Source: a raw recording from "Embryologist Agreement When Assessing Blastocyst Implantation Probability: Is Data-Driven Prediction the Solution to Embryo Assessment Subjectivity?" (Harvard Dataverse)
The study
143 time-lapse recordings, each of one human IVF embryo. Embryologists and a computer model graded the videos for implantation probability, so that their assessments could be compared. There are no treatment or control groups.

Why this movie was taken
It is one of the 143 recordings, not chosen for what it shows, and may be uneventful. Its grades and outcome are not given. One living embryo sits in a round microwell of a time-lapse incubator (EmbryoScope-type, inferred); the large ring is the well wall. Grey is label-free transmitted light at one focal plane, so there is no marker and out-of-focus parts may be missed. 438 frames, about 15 min apart with slightly uneven spacing, run from 1.3 to 110.5 h on the instrument's clock (zero inferred to be insemination); frame 100 = 26.0 h, 200 = 51.0 h, 300 = 76.0 h, 400 = 101.0 h. No stimulus or treatment is recorded; insemination method and culture conditions are unknown. Pixel size is not recorded. The compressed source was shrunk to 360 px, with corner labels blanked, fixed contrast and no registration. Abrupt whole-field shifts in position, focus or brightness are probably instrumental or from dish handling.

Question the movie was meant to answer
How does this embryo's appearance change over the recording, when, and what visible features could be used to grade it?

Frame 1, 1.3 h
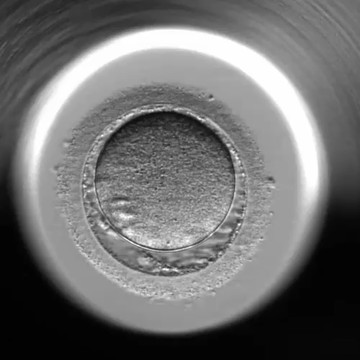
The system is a single human egg at the very start of development, enclosed by its zona pellucida, the glycoprotein coat that will hold the dividing cells together. In a typical human zygote, sperm-triggered calcium oscillations restart meiosis, a second polar body is extruded within a few hours, and two pronuclei form, then break down at around a day. Cleavage follows on maternal stores, with the embryo's own genome taking over mainly around the four- to eight-cell stage, before compaction and blastocyst formation. The recording can test how far this embryo follows that course, and with what timing, symmetry and fragmentation.

At 1.3 h the egg is one undivided, spherical cell with a smooth, intact membrane and finely granular cytoplasm. No pronucleus is visible, as expected this early, so the frame cannot establish fertilization. The zona is thick and free of cumulus cells; such early stripping probably points to ICSI. The perivitelline space is wide on one side and holds granular, strand-like material, perhaps cell remnants or matrix, in which I cannot identify a polar body with confidence. The few relief-like ripples near one edge of the egg could be a polar body lying over it, a surface fold or a cytoplasmic inclusion.

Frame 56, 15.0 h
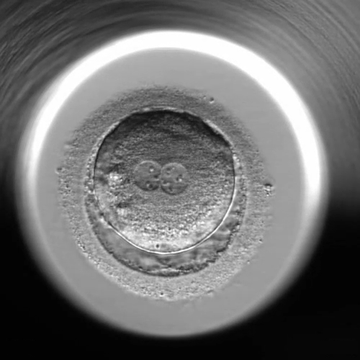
The egg has been fertilized: it now holds two pronuclei, the pattern expected when one maternal and one paternal genome are each packaged in a nuclear envelope. None is discernible through 5.8 h. By 8.3 h one is faintly outlined, with a probable second beside it, and by 10.5 h the two lie side by side. They enlarge and sharpen by 12.8 h, then change little by 15.0 h, remaining separate, similar in size and near the cell centre. In zygotes generally, the sperm's microtubule aster and dynein bring pronuclei together while import swells them and DNA replicates. Each contains several nucleolar precursor bodies, a gradable feature.

The cytoplasm also reorganizes: by 12.8 h granules have withdrawn from part of the cortex, leaving a paler rim, probably through microtubule-based inward movement of organelles. The ripples near one edge fade by about 2.8 h, then between 3.0 and 3.5 h two distinct patches appear over the egg surface and persist. That timing would suit extrusion of a second polar body beside the first, expected within about five hours of sperm injection, but a body lying over the egg cannot be told from a surface fold here, so it remains unconfirmed.

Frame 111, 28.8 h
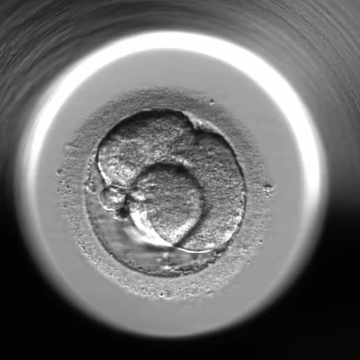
The embryo goes through its first mitosis, and what starts as an ordinary cleavage turns irregular within an hour. The pronuclei stay paired while shifting relative to each other, and both vanish between 20.0 and 20.3 h. The still-round zygote then has evenly granular cytoplasm, consistent with envelope breakdown as CDK1 activity rises and the spindle assembles. About 2.5 h later, between 22.5 and 22.8 h, it cleaves into two smooth, overlapping cells.

From 23.5 h one of these blastomeres indents and ruffles, and by 24.0 h it has pinched into smaller lobes, while its sister stays smooth and has probably re-formed a nucleus by 26.5 h. By 28.8 h three main rounded outlines of unequal size are visible. This fits the rapid 1-2-3 cleavage described in other embryos, where one daughter divides again within 5 h (PMC10772106). An hour is too short for another round of DNA replication, so the second furrow probably split chromosomes of the same mitosis, perhaps on a multipolar spindle; tripolar mitoses can leave sub-diploid cells (PMC5575028). One focal plane cannot show whether each small cell is nucleated.

The small bodies now beside the cells lie near the earlier two patches, supporting polar bodies there, though some may be fragments.

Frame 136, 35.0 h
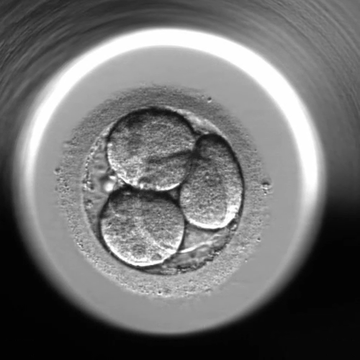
The embryo has probably reached four cells, by two separate steps. By 30.8 h one large and two smaller blastomeres have clear boundaries, and the two smaller ones persist undivided. The large cell stays whole, with evenly granular cytoplasm and no discernible nucleus at 31.8–33.0 h, as expected on entering mitosis. It cleaves between 33.0 and 33.5 h: a smaller daughter now sits at its site, while faint arcs crossing the lower gap and neighbouring cell mark the probable sister in another focal plane. Three cells around one above or below suggest a roughly tetrahedral packing.

That division comes about 10.5 h after the first cleavage, close to a usual second cell cycle. The partition of the other half barely an hour after that cleavage therefore remains the anomaly, probably a first mitosis completed in two unequal steps, and its chromosome content is unknown. Cell size and low fragmentation now look favourable, so a single image at 35.0 h would conceal the irregular route.

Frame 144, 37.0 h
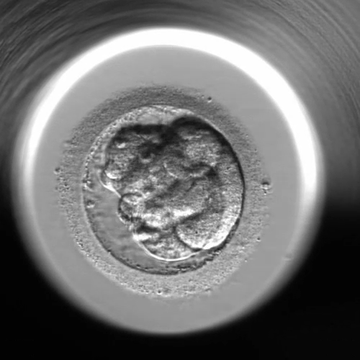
The two smaller older blastomeres probably enter their next division almost together, with violent cortical activity and fragmentation. They barely change through 35.8 h. At 36.0 h their membranes begin to distort where they face the perivitelline space. By 36.3 h both are deforming, the lower one has pushed out rounded blebs, and their interiors are evenly granular with no discernible nucleus, as expected in mitosis. By 36.8–37.0 h they have become an overlapping, lobed mass that has drawn away from the zona on that side. The recently formed neighbour along the zona stays comparatively smooth, so this is not embryo-wide collapse.

Probably actomyosin contraction during cytokinesis squeezes out cytoplasm where the cortex is weak; disordered furrowing from abnormal spindles, or fragmentation without completed division, could look similar. Both cells come from the early-partitioned half and divide about 12 h after it split, 2–3 h behind the large cell, which fits all three having started this cycle from one first mitosis. Cell number is unreadable, and the low fragmentation noted at 35.0 h no longer holds, though some blebs may be resorbed.

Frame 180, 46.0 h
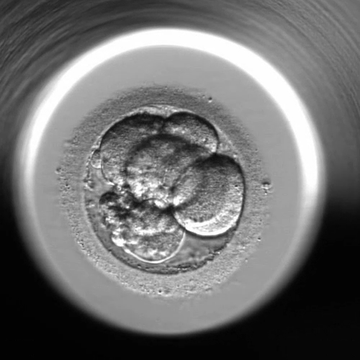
The embryo settles into a slower phase after the burst of division: blastomeres re-round, while lost cytoplasm persists as fragments. By 38.5 h smooth outlines re-emerge from the lobed mass, and by 40.0 h several cells are separable, supporting at least some completed cytokinesis at 36–37 h. Fragmentation continues, however: a lumpy body facing the perivitelline space at 38.5–40.0 h is replaced by a cluster of small vesicles by 41.5 h, which persists at 46.0 h. Most blebs were therefore not visibly resorbed; the body may be a fragmenting blastomere or loosely packed fragments separating.

Two adjoining central outlines at 40.0–41.5 h give way to one large rounded profile by 43.0 h. Cell sliding could explain this, but so could failed cytokinesis or blastomere fusion. The cell along the zona stays undivided, becoming rounder after 44.5 h, perhaps approaching mitosis or simply shifting with its neighbours. About five larger bodies are visible at 46.0 h, unequal and without clear nuclei, so size asymmetry and localized fragmentation now count against its grade.

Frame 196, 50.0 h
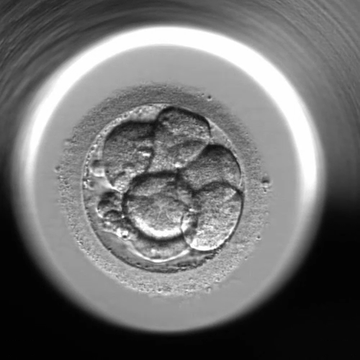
The embryo enters its next round of cleavage with one clean division, while the other blastomeres lag. The rounded cell along the zona, a daughter of the 33–34 h division, is still whole at 47.3 h and is two adjoining cells by 48.0 h, so its rounding was indeed an approach to mitosis. Its cycle of about 14 h is plausible for this stage, and similar daughters without obvious new fragments suggest orderly spindle and furrow function in this lineage, though chromosomes are not visible. The two cells stay distinct and broaden against their neighbours by 50.0 h.

Between 49.3 and 50.0 h the large central cell comes to lie over the lowest body, exposing a clear border between the two cells behind it. Sliding as contacts readjust is the likelier cause, but a hidden division is possible. About six larger bodies are visible. The lowest now looks like a smooth body beneath vesicles, and the fragment cluster persists beside it, so asynchrony and localized fragmentation remain gradable defects.

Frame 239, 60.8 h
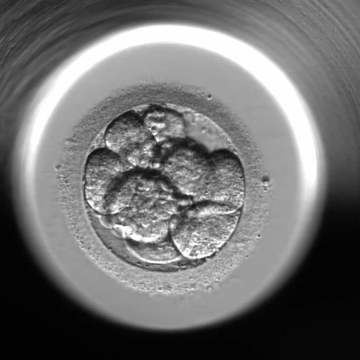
The embryo advances slowly and unevenly, with one probable clean division and much cell sliding. The large blastomere beside the topmost cell is whole at 52.5 h. By 53.0 h a smaller, smooth cell occupies its place and a second emerges beside it toward the topmost cell, about 16 h after the 36–37 h burst, although one could have slid out from behind its neighbour.

The large central cell moves outward by 50.8 h, exposing vesicles at the embryo's core. From about 55.5 h these vesicles and a coarse, lobed surface come to cover that cell's site while the lowest body reappears, favouring sliding over hidden division at 49–50 h. The mass is probably the same blastomere rolled back under fragments, though it could be breaking up.

Between 60.5 and 60.8 h the topmost cell abruptly gives way to a cell of similar breadth displaced inward, a small vesicle-bearing body against the zona and an empty gap. No furrow is seen and the cell keeps its size, so displacement is likelier than unequal cytokinesis with shedding, though a hidden division is possible. The pair formed at 48.0 h remains undivided. About seven or eight larger bodies keep distinct borders, so compaction has not begun.

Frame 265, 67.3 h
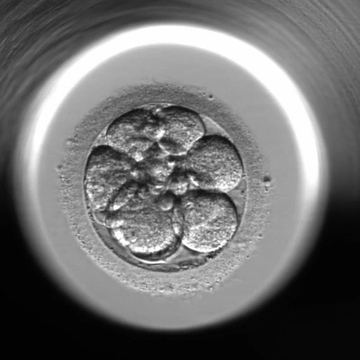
The embryo mainly rearranges its cells, with no clean division visible. The gap left by the topmost cell is refilled by 61.3 h, when a smooth, nearly full-sized cell again lies against the zona and the inward-displaced profile has gone. The displacement was therefore brief, about half an hour, and reversible, although a smaller profile beneath the cell leaves a hidden division possible.

Two large blastomeres on the adjoining side round up, one by 64.0 h and its neighbour more gradually, opening a cleft between them. Rounding can precede mitosis, but neither visibly cleaves, so loosened contact or sliding is also plausible. The coarse lobed mass resolves into a large, smooth-edged cell by 67.3 h, favouring an intact blastomere that had been covered by fragments. Vesicles now crowd the core, where they may limit cell contact. About six large peripheral cells plus unresolved central bodies keep distinct borders, without compaction; slow progress, fragmentation and asymmetry remain unfavourable grading features.

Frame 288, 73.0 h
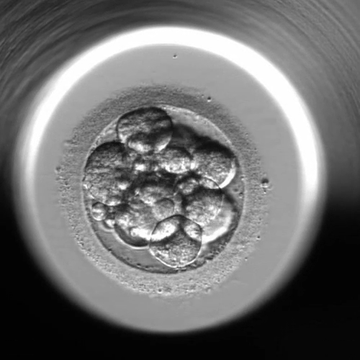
The embryo resumes cleavage in a staggered burst. The rounded blastomere nearest the lowest cell divides between 69.3 and 70.3 h: its single large profile gives way to a smaller focused cell and a blurred one, probably daughters stacked at different depths. Its rounding since about 64 h was therefore probably preparation for mitosis, though unusually prolonged if continuous. The lowest cell may have divided earlier, because a small, smooth cell appears beside it by 68.3 h and persists; emergence from another plane is also possible.

Its other rounded neighbour shrinks abruptly between 71.0 and 72.0 h, with a blurred mass beside it, suggesting another division or a tilt out of focus. A cell near the top also sinks out of focus from 68.3 h, so rearrangement accompanies cleavage.

About nine or ten larger bodies are now visible, a reasonable number for day 3, but they are unequal. Fragments persist at the core and collect against the zona, and the cells remain rounded and loosely attached, without compaction.

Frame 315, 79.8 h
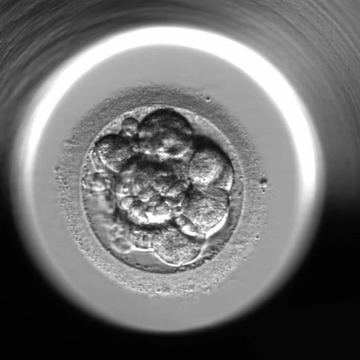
The embryo begins to tighten some cell contacts, then one blastomere on the opposite flank abruptly breaks up or divides. From 75.3 h the lowest cell and the cells along the adjoining flank gradually broaden against one another. This suggests early, local compaction, which in other embryos depends on E-cadherin adhesion and cortical actomyosin tension, though their borders remain distinct. A new border within the upper flank cell by 75.3 h may mark a division or two overlapping cells.

The large blastomere opposite changes shape slowly, becoming wedge-like and stretched to the zona by 78.8 h. By 79.8 h its profile is gone: a much smaller round cell, a vesicle, and scattered fragments along the zona take its place, leaving a gap. Cytokinesis with heavy shedding, resembling 36–37 h, is probable; fragmentation without division, or a remnant moving out of focus, is possible. The coarse, vesicle-covered central mass persists, and fragments and uneven contact remain unfavourable grading features.

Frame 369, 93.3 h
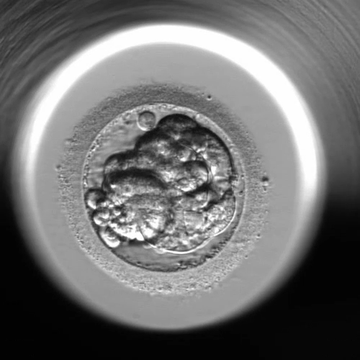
The embryo compacts into a morula, though incompletely and with one interruption. Borders between the flank cells opposite the recent break-up fade from 82.0 h and are hard to see by 84.0 h. Between 84.5 and 85.3 h cells on that flank round up again, one bulging clear of the mass, and a new border appears among the lowest cells. This is probably a cluster of divisions, since mitotic cells round up and loosen their contacts, though sliding is possible. Borders fade again from about 86 h and the bulging cell is drawn back by 88 h. By 88.8 h the lower cells have joined a smoother outline drawn back from the zona. E-cadherin adhesion and cortical actomyosin tension probably drive this, preparing outer cells to polarize and seal as trophectoderm.

A substantial cell fills the earlier gap by 80.8 h, so division or displacement now seems likelier than wholesale break-up of that blastomere.

The coarse, vesicle-covered body persists as a separate dome at the edge, with fragments gathered outside it, suggesting partial exclusion from compaction. The round upper cell, distinct through 91.0 h, is absent by 93.3 h, either incorporated or shifted. Thin arcs and a paler flank could reflect flattened cells or early fluid, but no definite cavity is visible. Day-4 compaction is favourable; excluded material is not.

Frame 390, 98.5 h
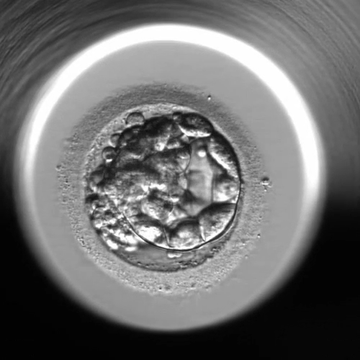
The embryo begins to form a blastocyst: its outer cells are now working as a sealed, fluid-pumping epithelium. A narrow cavity opens along the compacted flank at about 93.8 h and enlarges through 96.0 h under a stretched wall cell, so the paler flank at 93.3 h was probably early fluid or flattening cells. In other embryos, Na⁺/K⁺-ATPase drives ions and water inward while tight junctions hold the fluid.

Between 96.0 and 96.3 h the cavity abruptly disappears and rounded cells fill its site. A slit returns at 97.0 h, beside a wall cell that has rounded up; the cavity is clearly open by 97.3 h and larger at 98.5 h. A brief junctional leak, perhaps during division of a wall cell, would explain this. Cell movement across the focal plane is possible, but the excluded fragments stay in focus. Recovery within about an hour suggests resealing.

Wedge-shaped cells now line a smooth outer contour, probably early trophectoderm. The coarse dome loses its distinct edge, perhaps incorporated or covered, while fragments stay outside. Cavitation at this time is favourable, but no discrete inner cell mass can be graded yet.

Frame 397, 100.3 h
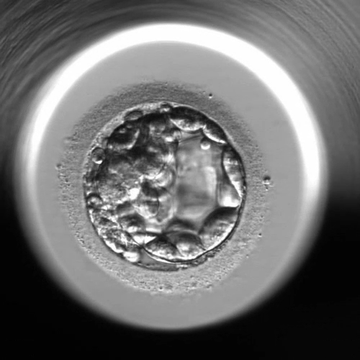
The embryo is now a young blastocyst, and its outer epithelium holds fluid well enough to inflate it. The cavity widens through 99.0–99.3 h, is clearly larger by 99.8 h and keeps growing to 100.3 h without another collapse. This strengthens the earlier reading that any leak had resealed, with ion and water transport now outpacing loss.

Fluid pressure probably drives the shape changes. The wall cells on the cavity side become thinner and more curved, as expected of stretching trophectoderm. The whole embryo swells toward the zona, narrowing the perivitelline space below it and pressing the excluded fragments against the coat.

The remaining cells are displaced to the opposite side, where smooth, rounded profiles bulge into the cavity from 99.8 h. Some may be inner cell mass precursors, but they are loosely arranged and overlap wall cells. A small round body stays by the upper cavity wall, probably a trapped fragment. Expansion is favourable; the few, large wall cells and retained fragments are less so.

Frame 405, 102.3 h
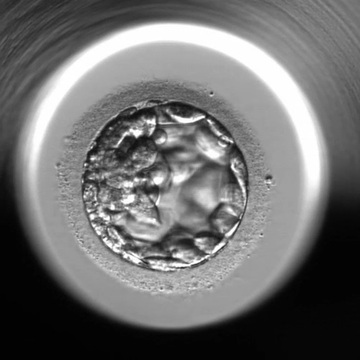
The blastocyst keeps inflating and its cavity now spreads around the inner cells, so fluid transport still outpaces leakage. Between 100.5 and 101.5 h fluid opens space beneath the cell clump. By 102.0–102.3 h the outer epithelium nearly fills the zona, closing the lower perivitelline gap and flattening fragments against the coat, which remains thick. Stretching probably also exposes the faint polygonal facets across the cavity, likely wall cells seen face-on and out of focus.

The large wall cell on the lower cavity side rounds up by 102.0 h and is replaced by two smaller, separated profiles at 102.3 h, suggesting a trophectoderm division, though a shift in focus is possible. The cavity stays open, so the junctions apparently hold, and division need not cause a leak like the one proposed at 96.8 h.

The inner clump becomes better delimited but stays lobed and coarse. A rounded protrusion into the cavity at 101.3–101.5 h later recedes. Expansion is favourable; a loose, fragment-bearing inner mass is less so.

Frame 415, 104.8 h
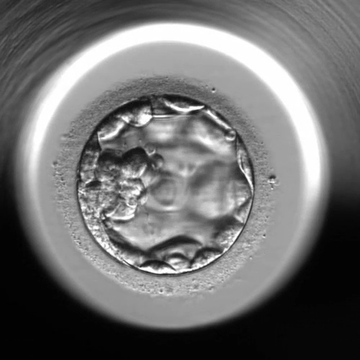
The blastocyst passes from filling its zona to stretching it, so its epithelium now holds enough pressure to deform the coat. The embryo's diameter grows by roughly 6% (about a fifth in volume, if spherical), and specks on the coat move outward less than its inner edge does, indicating a slightly thinner zona. No collapse interrupts this.

Fluid also separates the inner clump from the upper wall: a gap opens by 103.5 h and widens through 104.8 h, leaving a smaller, better-bounded cluster of rounded cells anchored to one side. This is probably the inner cell mass, made more discrete mainly by peeling from wall cells, though it remains lobed. A small round body moves with the cluster's upper edge and a second appears beside it by about 103.3 h, while another stays fixed against the upper cavity wall; they may be fragments or extruded cells.

The rounded cell on the lower cavity flank flattens by 103.5–104.3 h, supporting the proposed trophectoderm division. Expansion and a discernible inner mass are favourable; a sparse wall is less so.

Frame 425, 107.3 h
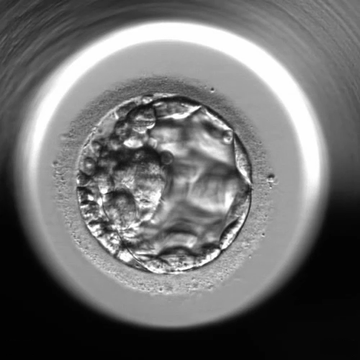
The blastocyst keeps stretching its zona, then abruptly loses fluid in a partial collapse. Its diameter grows by about another 6% through 107.0 h, while the inner cluster draws into a narrower projection with a smooth, rounded tip, suggesting continued fluid accumulation and cell rearrangement.

Between 107.0 and 107.3 h, within about 15 minutes, the epithelium beside and above the inner mass pulls away from the zona, exposing rounded bodies, probably cells and excluded fragments, in the reopened perivitelline gap. The zona returns to roughly its 104.8 h size, suggesting elastic recoil as pressure falls. A transient junctional leak under tension, perhaps with actomyosin contraction, is likely; no zona breach is visible. The opposite wall stays near the zona and a large cavity remains, so the whole epithelium has not failed.

The inner mass now looks broader, but this probably reflects crowding by retracted wall cells rather than growth, making its grade unreliable here. Re-expansion would indicate that the junctions can reseal.

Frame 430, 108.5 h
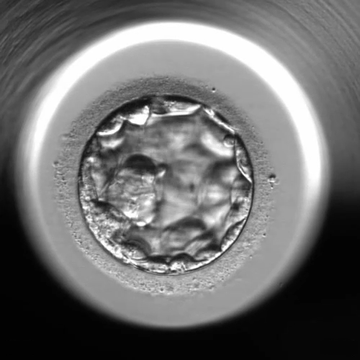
The blastocyst reseals its epithelium and refills within about 45 minutes, so the collapse was a transient leak rather than loss of the barrier. The retracted wall is already moving outward at 107.5 h and meets the zona again by about 108.0 h, with pumping probably outpacing loss once tight junctions closed. The zona meanwhile goes on recoiling, to about 8% below its 107.0 h diameter by 107.8 h, then widens slightly by 108.5 h. The embryo has thus refilled its coat and only begun to stretch it again.

Returning pressure reshapes the cells: two rounded wall cells above the inner mass flatten into crescents, and the excluded bodies merge into a coarse layer along the zona. The inner mass narrows as the wall withdraws, supporting crowding as the cause of its earlier breadth. It tapers toward its attachment at 107.8–108.3 h. At 108.5 h a gap separates its lower tip from the lower wall in this plane, though contact above or below could remain.

Rapid recovery is favourable; the inner mass is again gradable, as a modest, coarse cluster with a small body still at its tip.

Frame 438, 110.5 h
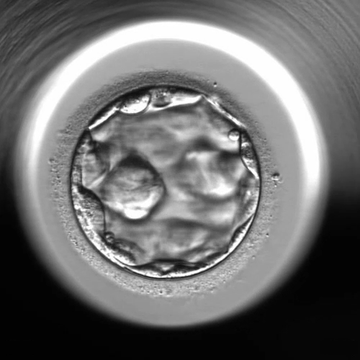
The blastocyst re-expands past its pre-collapse size, showing that the resealed epithelium holds under renewed load. Its diameter rises about 8% without another collapse, exceeding the 107.0 h maximum by about 1%, while specks on the zona surface move outward less than its inner edge, so the coat thins further. Wall cells above the inner mass flatten into thin crescents, but few, broad trophectoderm cells span the circumference. No zona breach is visible.

The inner mass rounds up into a compact, smoother cluster, probably through cell adhesion and cortical tension. A lower lobe reaches back toward the wall at 109.0–109.5 h and retracts by 110.3 h, so its separation there was not final at 108.5 h. The small body merges with the cluster's outline by 109.8 h and is then indistinct, perhaps incorporated or out of focus.

The recording ends with an expanded blastocyst: strong expansion and a compact but modest inner mass, against sparse trophectoderm, retained fragments and irregular early cleavage. Appearance cannot establish chromosome content or implantation.

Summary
A fertilized human egg cleaves on maternal stores, then its cells adhere, seal into an epithelium and pump fluid inside the zona. Here two pronuclei were visible by 8.3–10.5 h and vanished between 20.0 and 20.3 h. The zygote cleaved into two cells by 22.8 h, but one of them split again at 23.5–24.0 h, giving about three unequal cells. The large cell divided at 33.0–33.5 h, and the two smaller ones underwent a blebbing, fragmenting episode at 36–37 h, probably cytokinesis. Slow, asynchronous cleavage gave roughly nine or ten larger bodies by 73 h. Cell borders faded from 82 h as most of the embryo compacted, with cells rounding up again briefly at 84.5–86 h and fragments left outside. A cavity appeared at about 93.8 h, disappeared at 96.3 h, then reopened by 97.3 h and expanded. By 102.3 h the blastocyst nearly filled its zona, and it then stretched it. A partial collapse between 107.0 and 107.3 h was refilled by about 108 h, presumably because tight junctions resealed and ion-driven pumping continued. At 110.5 h the blastocyst was expanded, with a compact inner cluster, few broad wall cells and a thinned zona.

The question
The movie answers this partly. The timing of visible stages is clear: pronuclei (8.3–20.0 h), first cleavage (22.8 h) with its early further split (24.0 h), compaction (82–93 h), cavitation (93.8 h) and expansion (99–110.5 h). Gradable features are pronuclear number and nucleoli, division pattern, cell symmetry, fragmentation (37 and 46 h), cell number (73 h), completeness of compaction, expansion, inner mass and trophectoderm (102.3 and 110.5 h), and collapse with recovery (107.3–108 h). Irregular cleavage, fragmentation and sparse trophectoderm count against it; timely, strong expansion counts for it. Exact cell counts, several divisions and inner-mass identity remain uncertain in one focal plane. One embryo without grades or outcome cannot show which features predict implantation.

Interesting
First, a rapid 1-2-3 cleavage preceded incomplete compaction and yet a well-expanded blastocyst. The embryo may have tolerated abnormal cells or left some out of compaction: in one series every blastocyst with abnormal early cleavage came from a partially compacted morula, which the authors read as possible self-correction (PMC10772106). I am confident of the early split but not of its chromosomal consequence. Multi-plane imaging with live chromatin and spindle labels in research embryos, then single-cell sequencing of embryo and excluded material, would test this.

Second, fragmentation was localized: at 36–37 h the two blastomeres from the early split blebbed while their neighbour stayed smooth. This could reflect lineage-specific spindle or cortical defects. I am confident of the localization, unsure of the cause. Lineage tracing with actomyosin and spindle imaging would test it.

Third, the cavity disappeared at 96.3 h and partly collapsed at 107.3 h, each time within about 15 minutes, and recovered within about an hour. Leaks may occur when wall cells divide or when tension peaks. The second collapse is clear; the first could be cell movement across the focal plane, and both mechanisms are guesses. Volume imaging with a junction label and extracellular tracer, plus inhibiting Na⁺/K⁺-ATPase or myosin, could separate leak, contraction and pumping.

